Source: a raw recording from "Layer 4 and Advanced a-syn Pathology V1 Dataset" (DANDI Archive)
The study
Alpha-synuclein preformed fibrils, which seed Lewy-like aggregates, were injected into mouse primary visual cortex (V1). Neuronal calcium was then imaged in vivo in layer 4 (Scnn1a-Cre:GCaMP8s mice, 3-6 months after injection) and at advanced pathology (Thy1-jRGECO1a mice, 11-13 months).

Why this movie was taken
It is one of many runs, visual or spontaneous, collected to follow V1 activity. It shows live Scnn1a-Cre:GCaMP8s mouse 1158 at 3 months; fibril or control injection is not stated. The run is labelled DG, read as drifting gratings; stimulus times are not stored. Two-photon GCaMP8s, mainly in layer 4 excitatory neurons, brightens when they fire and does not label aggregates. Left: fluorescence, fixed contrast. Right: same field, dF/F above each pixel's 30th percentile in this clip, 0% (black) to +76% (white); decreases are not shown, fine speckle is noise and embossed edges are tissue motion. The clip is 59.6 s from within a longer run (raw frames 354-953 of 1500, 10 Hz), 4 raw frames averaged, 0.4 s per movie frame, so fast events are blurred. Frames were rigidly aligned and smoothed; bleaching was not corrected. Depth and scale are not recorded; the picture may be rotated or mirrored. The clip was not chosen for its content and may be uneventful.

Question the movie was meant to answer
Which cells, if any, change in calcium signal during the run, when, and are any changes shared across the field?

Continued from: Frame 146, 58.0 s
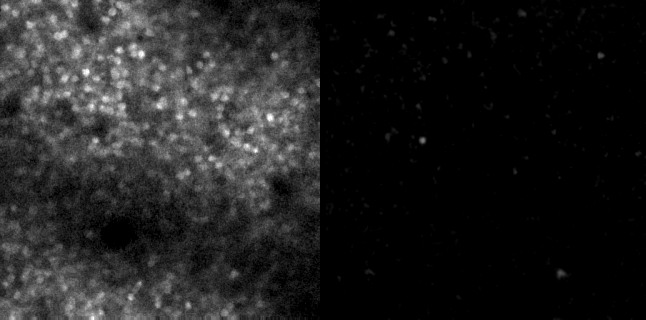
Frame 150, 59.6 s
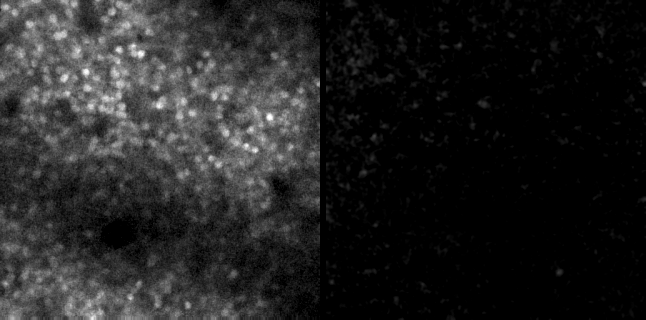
Layer 4 ends the clip close to its resting calcium level, as the last few active neurons fade and none clearly replaces them. The soma at the band's lower-left margin drops to a trace by 58.4 s and is essentially gone by 58.8 s. The neuron on the sparsely labelled side remains visible until 58.8 s and then sinks into the speckle. The lower-patch neuron weakens but is still faintly raised at 59.6 s. These staggered declines fit firing that slows separately in each cell, followed by calcium clearance. Resting somata remain visible throughout, so the neurons have not left the imaging plane, and overall fluorescence is no lower than in earlier troughs, so bleaching is not needed to explain the quiet.

Faint neuropil signal on the right at 58.4 s and the left at 59.6 s is too weak and brief to call shared activity. Over the whole clip, somata show sparse, mostly cell-specific firing, while the diffuse elevation returns with a 4.0 s period and a similar amplitude of about 5% in every region. Such regularity fits neuropil paced by a repeated visual stimulus, though without stimulus times no rise can be tied to a particular grating.

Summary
Layer 4 excitatory neurons of V1 receive thalamic input and relay it within cortex. Spikes admit calcium, GCaMP8s brightens, and the signal fades as calcium is cleared. Throughout the clip a changing subset of these neurons was active among many labelled cells that stayed quiet. Roughly twenty to thirty stood above baseline at 0.0 s, and by 4.4 s that set had largely turned over. One of the largest active groups, over thirty cells, built up by 11.6-12.4 s, including a dense-band neuron that faded by 15.6 s. Scattered cells brightened nearly together at 20.8 s, and a neuron in the sparsely labelled region was strong at 25.2-26.0 s. Two band neurons swelled together around 32.0 s, and three widely spaced cells rose at 35.2-35.6 s. A left-end neuron dominated at 40.4-41.2 s and returned near 44.4 and 48.4 s, and a broader set became active at 46.8-47.6 s. Firing then thinned, and by 59.6 s almost all cells were near baseline. Diffuse signal rose and fell over the whole field, with a 4.0 s rhythm.

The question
The movie answers most of it. Individual neurons clearly change: different somata lead at 0.0, 13.2, 28.4 and 41.2 s, and their signals last from under a second to about 6 s. The strongest cases stay bright while the background falls, as at 13.2, 26.0, 36.4 and 41.2 s. Small groups rise nearly together at 20.8, 35.2-35.6 and 46.8-47.6 s, which hints at shared drive. The diffuse signal is shared across the field, rising and falling by about 5% every 4.0 s with the same phase and similar relative size in every region. Resting somata mostly keep their position and pattern through its dips, so motion and focus explain only some frames, such as 21.6 and 46.4 s. Three other grating runs in this dataset show the same period (3.9-4.0 s) and two spontaneous runs do not, so stimulus-paced neuropil activity is the best explanation. Without stimulus times no neuron can be tied to a grating, and without stated treatment nothing can be linked to alpha-synuclein.

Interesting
First, the neuron in the sparsely labelled region was active repeatedly, near 0.4-1.6, 25-26, 28.4-28.8, 37.6, 47-49 and 52.4 s, often with its field-edge neighbour. It may prefer a recurring stimulus or follow internal state. I am fairly sure of the repeats and unsure of the cause. Aligning its trace to grating direction, running and pupil size would test this.

Second, neighbouring neurons sometimes diverged and sometimes did not: one of a close pair climbed as the other weakened at 42.0 s, and one took over from another at 34.4-34.8 s, but a band pair rose together at 10.4-11.6 s. Largely intermixed tuning with weak local clustering, as described in mouse V1 (PMC4974656), could explain both, and so could chance. Confidence is moderate. Tuning maps with motion-corrected, neuropil-subtracted traces would separate these.

Third, the diffuse rhythm carries about a quarter of the field-wide fluctuation. Neuropil in layer 2/3 of mouse V1 responds to gratings more reliably than nearby cells (PMC5519560), and GCaMP8 sensors give strong, fast neuropil signals (PMC10060165), which could account for its one-step falls. Confidence that it is stimulus-paced is fairly high. The remaining irregular swings, such as the long troughs near 14-18, 38-39 and 50 s, could reflect arousal, brain motion or gain. Stimulus and behaviour records, with a calcium-insensitive second fluorophore, would test this.

